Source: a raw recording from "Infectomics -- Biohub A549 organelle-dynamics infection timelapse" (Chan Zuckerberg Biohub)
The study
Live A549 human lung adenocarcinoma cells carrying a fluorescent organelle reporter are filmed in 3D over time on Mantis, a combined label-free and light-sheet microscope, uninfected or infected with Zika or dengue virus. With this marker, the record lists 12 uninfected fields and 12 dengue fields (MOI 5).

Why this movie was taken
It is one uninfected control field (well B1; no virus or vehicle added), for comparison with infected wells. Nobody chose it for what it shows, so it may be uneventful. Top panel: fluorescence, green = SEC61B (endoplasmic reticulum). A viral sensor (magenta) is listed, but this well shows only background there, so its cells appear to lack it. Bottom panel: label-free phase of the same field, one plane. 50 frames, 26.6 min apart, 3.5 to 25.24 h after the plate's other wells were infected (taking the archive's start time as the first frame); 0.182 µm per pixel. Fluorescence is a projection that may not span the whole cell depth, shown at gamma 0.7 with fixed contrast; the brightest parts can saturate. Bleaching, drift and focus are uncorrected. Fields of one well can overlap.

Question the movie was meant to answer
How do the endoplasmic reticulum signal and the appearance and behaviour of uninfected cells change, if at all, over about 22 h?

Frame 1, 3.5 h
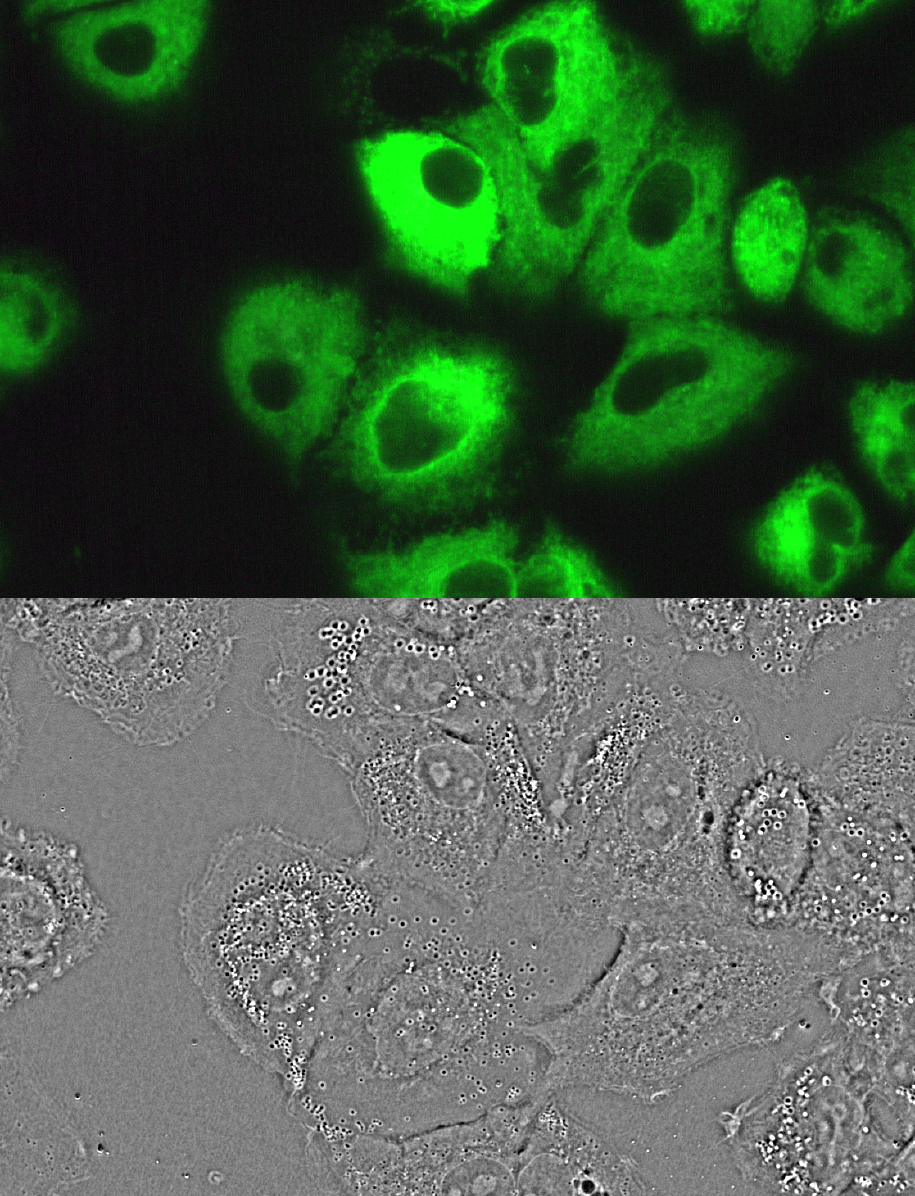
These are A549 cells, a lung adenocarcinoma line with alveolar type II features, growing as a loose, unfinished monolayer. Their reporter, SEC61B, is a subunit of the translocon, the channel that passes newly made secretory and membrane proteins into the endoplasmic reticulum (ER). The ER is one continuous membrane running from the nuclear envelope into peripheral sheets and tubules. Dengue and Zika viruses are known to rebuild this membrane into replication sites, so these uninfected cells show how much the ER varies and drifts without virus.

At 3.5 h the cells look healthy and mostly in interphase: they are spread, with thin lamellae and clear nucleoli in phase. SEC61B fills the cytoplasm and spares the nuclei, thinning toward the edges, where phase shows cell body extending beyond most of the visible ER. One broad cell has a sharp nuclear rim and dense ER gathered at one side of its nucleus. Another has streaks crossing its nucleus, probably folds of the envelope or ER lying over it.

Reporter level differs greatly between neighbours, from nearly dark to saturated, probably reflecting expression more than ER amount. Many cells hold refractile granules, probably lipid droplets or lysosome-related vesicles. One compact, thick-edged cell is poorly spread; it could be rounding for division, detaching or stressed.

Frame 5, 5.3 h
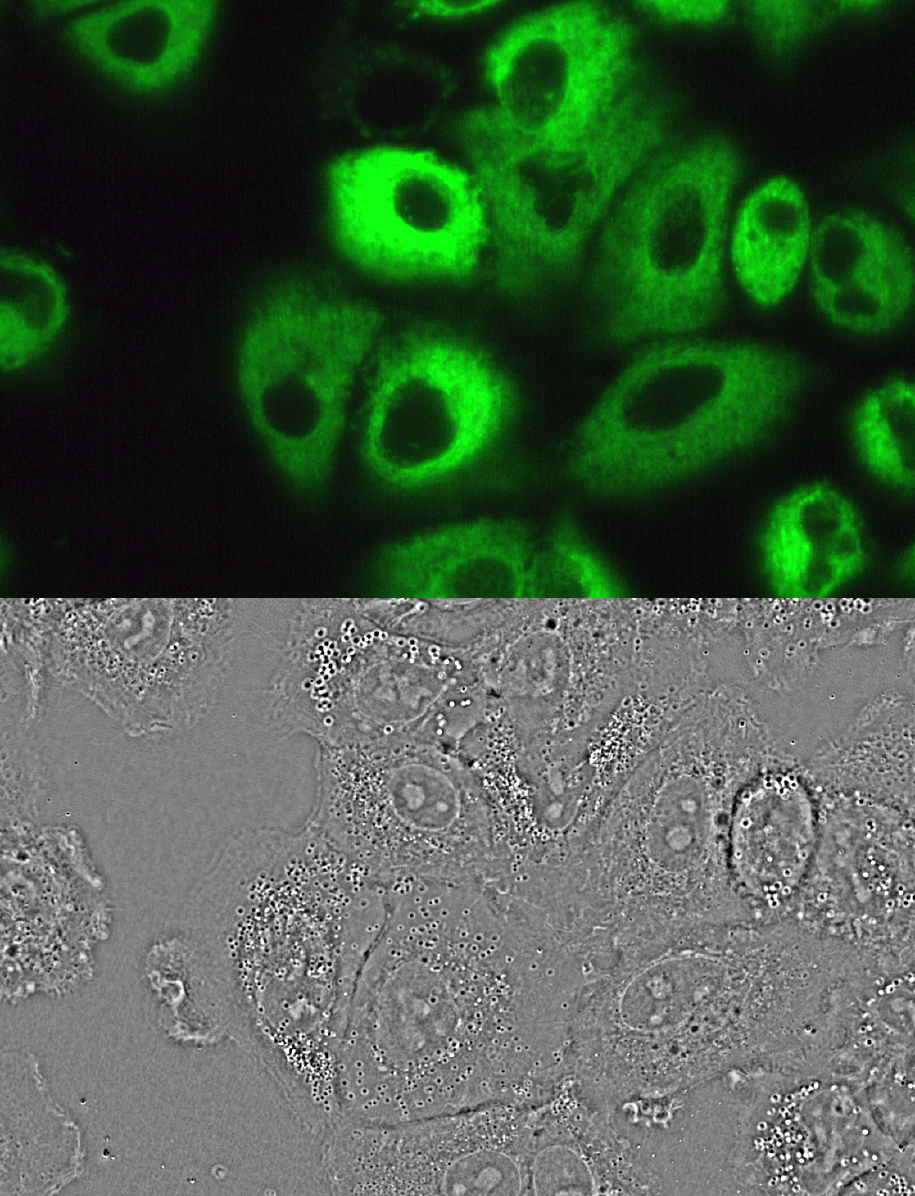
The monolayer is rearranging by crawling and edge remodelling, with no division or death in view. Lamellipodia probably drive this through actin assembly: folded ruffles show at several cell margins but rarely persist into the next frame, and the thick margin of the elongated cell facing its broad neighbour thins by about 4.8 h. The brightest cell shifts a few micrometres toward open substrate and widens, while the granule-rich cell narrows beside the broad cell as a sharper boundary forms between them.

SEC61B still marks a perinuclear ER mass, so the organelle follows each cell's changing shape. In the broad cell, lacy peripheral ER is clear until about 4.4 h and then fades, yet phase shows its lamella still spread; a higher optical section explains this better than ER retraction.

The compact cell keeps its shape and now shows a dark nuclear area, making mitotic rounding unlikely. A lobed nuclear outline persists in the cell with streaks, favouring envelope folds.

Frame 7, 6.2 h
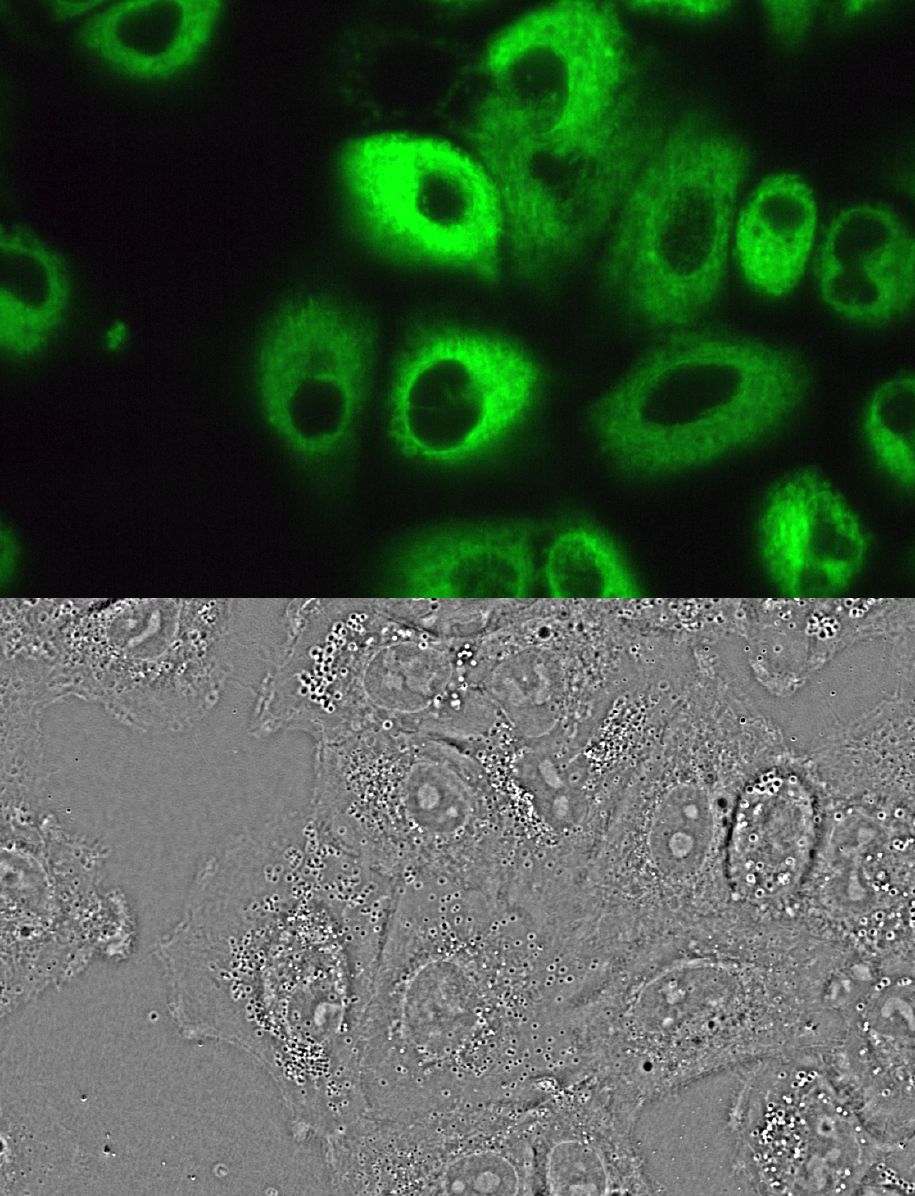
The granule-rich cell now spreads toward open substrate after its earlier narrowing: the folded ruffle at its free side is gone by 5.7 h and a broad, thin lamella lies there by 6.2 h, while its packed granules spread into a looser cloud. Renewed actin-driven protrusion and adhesion would explain this. Its sharp border with the broad cell softens, so the contact is still being remodelled.

The broad cell's lacy peripheral ER returns at 5.7 h and fades again by 6.2 h, which strengthens the case for a changing optical section. At 6.2 h fine SEC61B lines cross its nucleus from a sharp rim, probably envelope folds or overlying ER. A neighbour of the compact cell shows two dark nuclear areas joining into one bilobed outline, suggesting a lobed nucleus rather than two.

A ruffle on an isolated cell coincides with a separate SEC61B-channel patch, possibly peripheral ER lifted with the edge. No division or death is visible.

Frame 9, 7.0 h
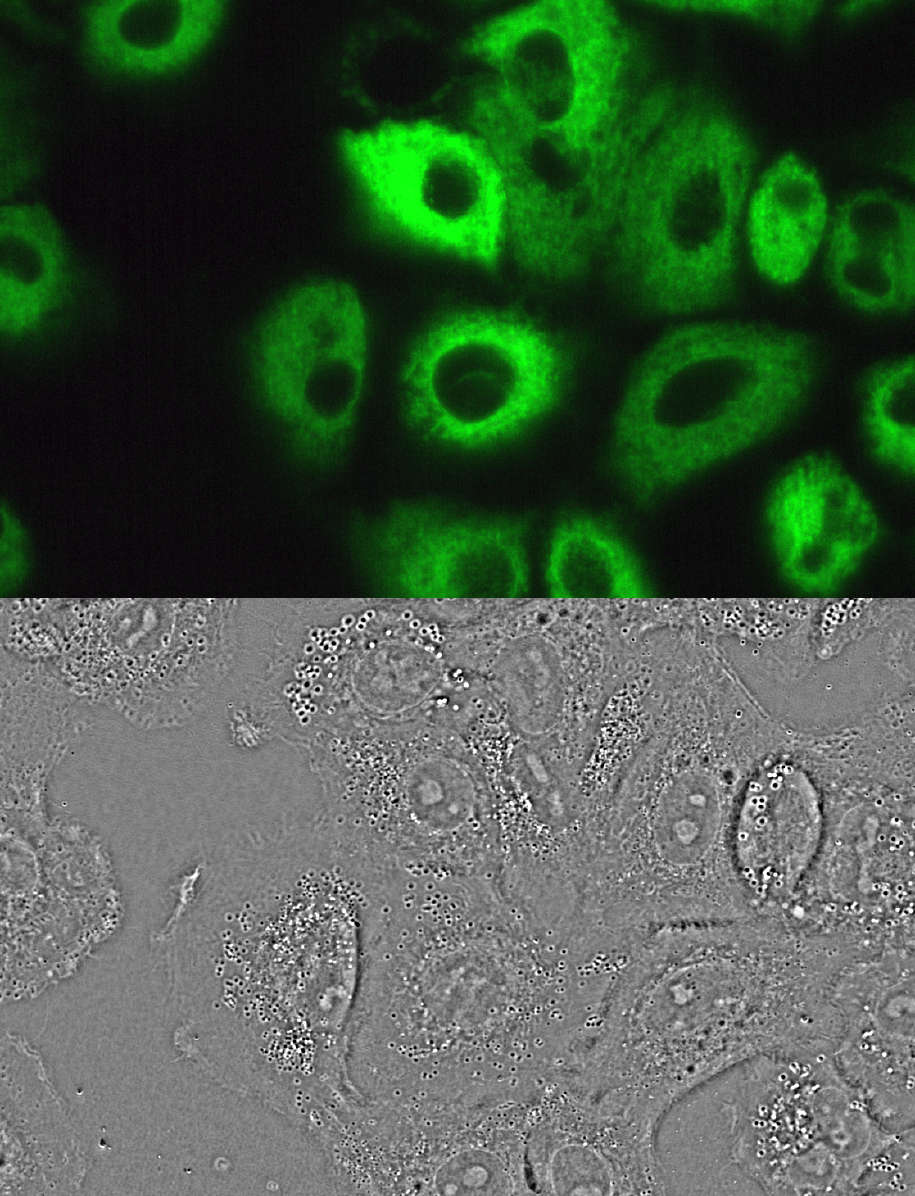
The cells keep swapping protrusion for contact tension. The granule-rich cell has stopped spreading: its granules draw in around an elongating nucleus, the border with the broad cell becomes thick and sharp, and a folded ruffle rises at its free edge by 7.0 h. Actomyosin pulling probably contributes. The elongated cell also gains a ruffled border toward its neighbours, and its ER broadens at the end that had tapered.

In the broad cell, the nucleus shifts a few micrometres relative to its neighbours, toward the side where ER was gathered, leaving SEC61B more evenly around it. This suggests the nucleus and ER are repositioned together, probably through cytoskeletal links. The lines over this nucleus vanish at 6.6 h and return as an arc, so they are either changeable folds or pass in and out of the section.

The isolated cell's ruffle flattens into a lamella and its SEC61B-channel patch disappears with it, supporting the lifted-edge idea. No division or death is visible.

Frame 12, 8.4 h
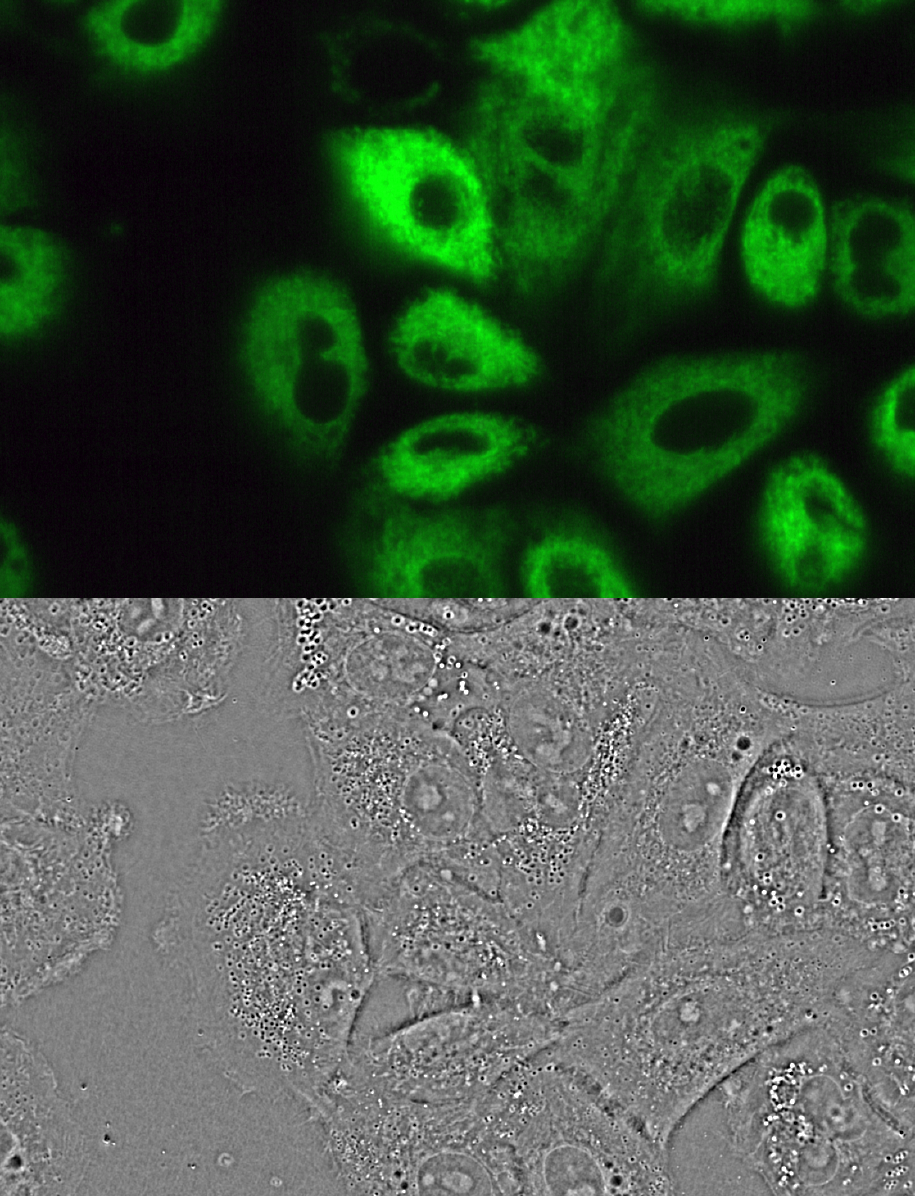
The broad cell divides, the first division seen in this movie. At 7.5 h it is still spread, with SEC61B lines crossing its nucleus. By 7.9 h it has rounded up, held by radiating retraction fibres, and phase shows a central band, probably chromosomes at a metaphase plate. The sharp nuclear rim is gone and SEC61B surrounds an irregular clear zone, fitting envelope breakdown with its membrane merging into the ER, as known from other cells.

By 8.4 h two daughters lie on either side of the former band, each with its own ER and an elongated dark nuclear area. Chromosome separation and furrowing, probably by an actomyosin ring, thus fell between frames. The daughters are already flattening and tapering, though whether they have fully separated is unclear.

The earlier nuclear lines and shift may partly reflect late G2 or prophase, when dynein can fold the envelope, rather than ordinary repositioning. The granule-rich neighbour broadens during this remodelling.

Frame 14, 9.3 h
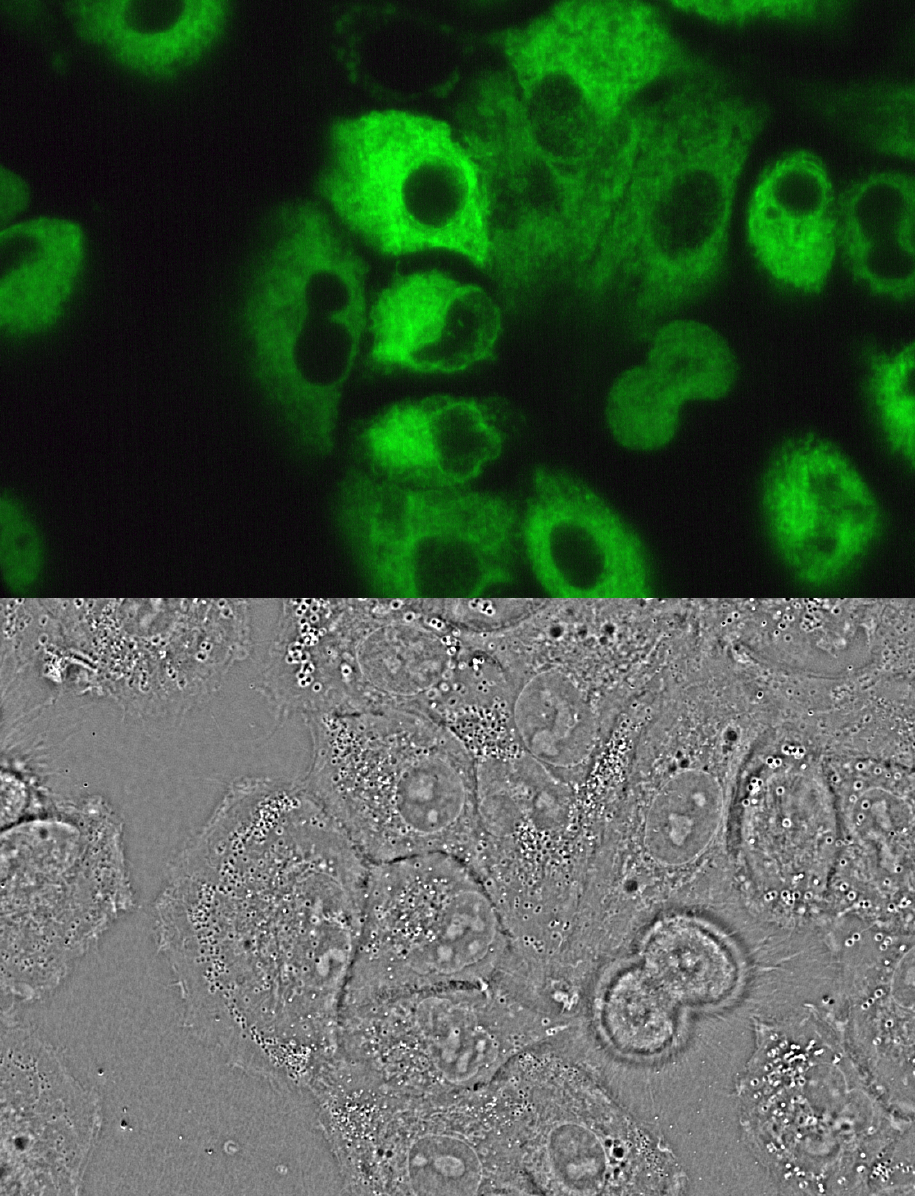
The elongated cell now divides, going from spread with an intact nuclear outline at 8.4 h to cleavage by 9.3 h. At 8.8 h its edges have pulled in, leaving retraction fibres, and SEC61B-marked membrane invades a shrunken, ragged nuclear area, fitting envelope breakdown. By 9.3 h it is two rounded lobes joined by a broad neck, so cytokinesis is under way, probably through actomyosin ring constriction. Metaphase and anaphase onset fell between frames.

The earlier daughters are leaving mitosis. SEC61B outlines a continuous rim around each nucleus at 8.8 h, and by 9.3 h the nuclei are larger, with nucleoli clear in phase, consistent with restored import and transcription. Both daughters flatten along a shared border, their ER massed on the side facing the granule-rich cell. That neighbour keeps spreading, its granules now lining its free side.

A cell at the field's edge thickens amid radiating fibres, possibly rounding for mitosis.

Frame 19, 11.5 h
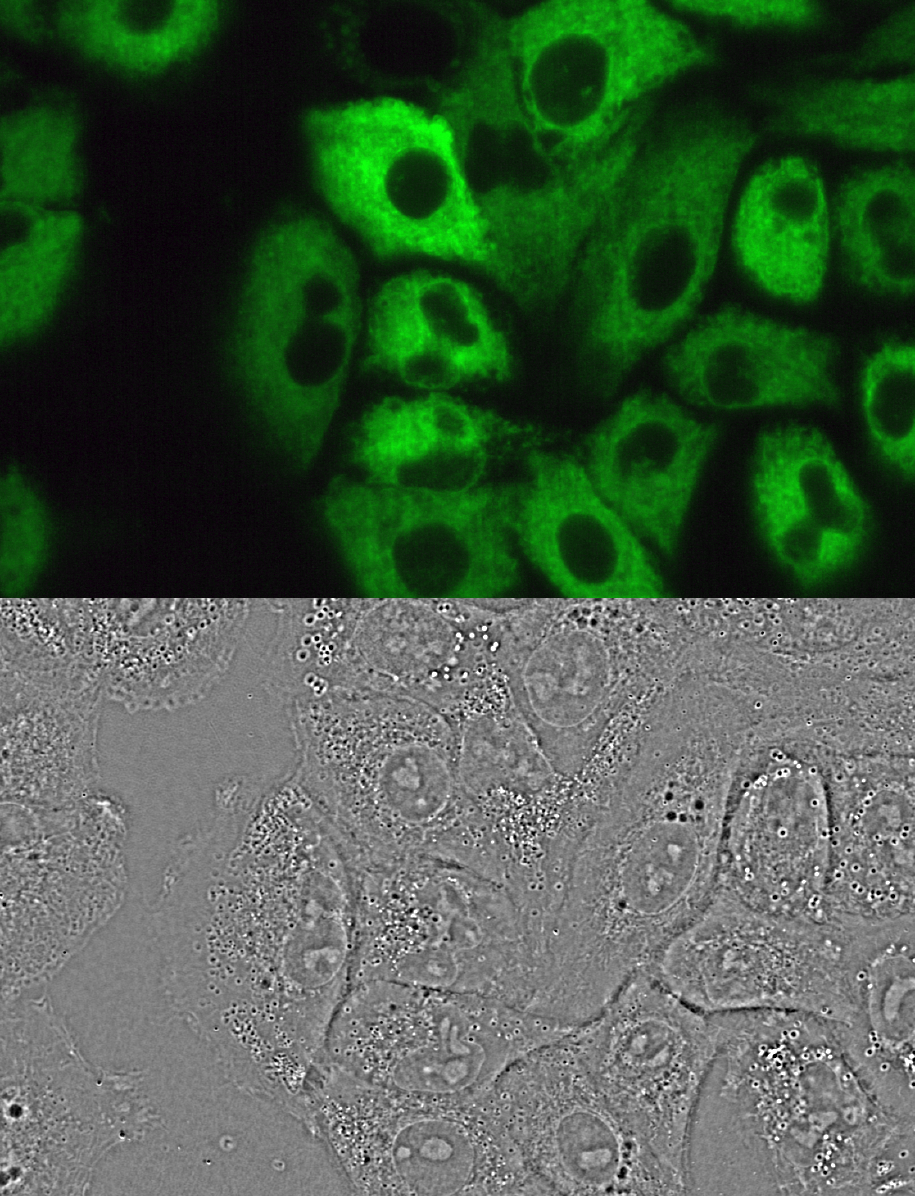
The elongated cell completes furrowing, and its daughters quickly rebuild an interphase form. By 9.7 h the two lobes are separate, flattened cells with SEC61B surrounding small, indented nuclear areas. This fast step fits actomyosin cortex relaxation and renewed adhesion. Slower spreading follows: by 11.5 h both daughters fill the gap and press against neighbours, their nuclei larger. SEC61B strands still reach into the nuclear areas at times, perhaps envelope folds. A refractile dot between the daughters at 9.7–10.2 h is probably the midbody, but final abscission cannot be resolved.

The broad cell's daughters do not regain simple round nuclei. SEC61B outlines ragged nuclear areas by 10.2 h, and by 11.5 h each shows two unequal dark compartments with ER between them. Cytoskeletal forces may be folding a soft, newly rebuilt envelope into lobes, but separate nuclear pieces left by chromosome missegregation are also possible.

The thickened edge cell is flat by 9.7 h, still pressed against the isolated cell that was already its neighbour before it contracted. Mitotic exit is plausible, but no second daughter comes into view.

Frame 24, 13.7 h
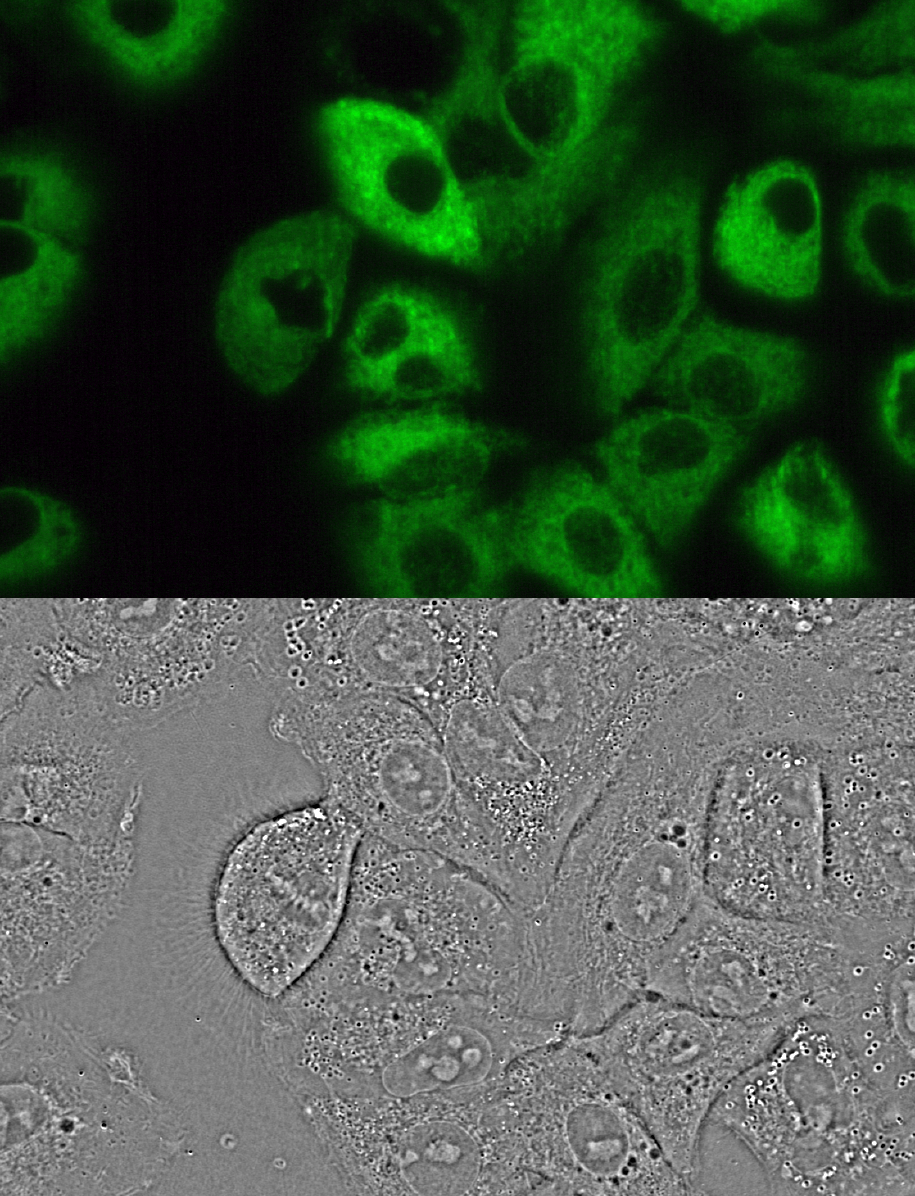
The granule-rich cell enters mitosis, the third cell here to do so clearly. It is still spread at 13.3 h, with SEC61B surrounding two dark nuclear lobes that had looked joined at 12.8 h. By 13.7 h it has pulled in its broad lamella and thickened amid radiating retraction fibres, while staying pressed against its neighbours. Adhesion loss and actomyosin tension probably drive this fast change. Phase shows an oblique band of clumps, probably chromosomes in prometaphase or metaphase, and SEC61B now surrounds a ragged clear zone, consistent with envelope breakdown. Its lobed nucleus did not prevent mitotic entry.

The broad cell's daughters diverge. In one, the two nuclear compartments give way to a single area by 11.9 h, and phase shows one smooth oval nucleus by 13.7 h, favouring a lobed nucleus over the missegregation raised earlier. Its sister still has two changing compartments, so either explanation remains possible there.

Speckled SEC61B over several other nuclei at 13.7 h probably reflects a shifted optical section.

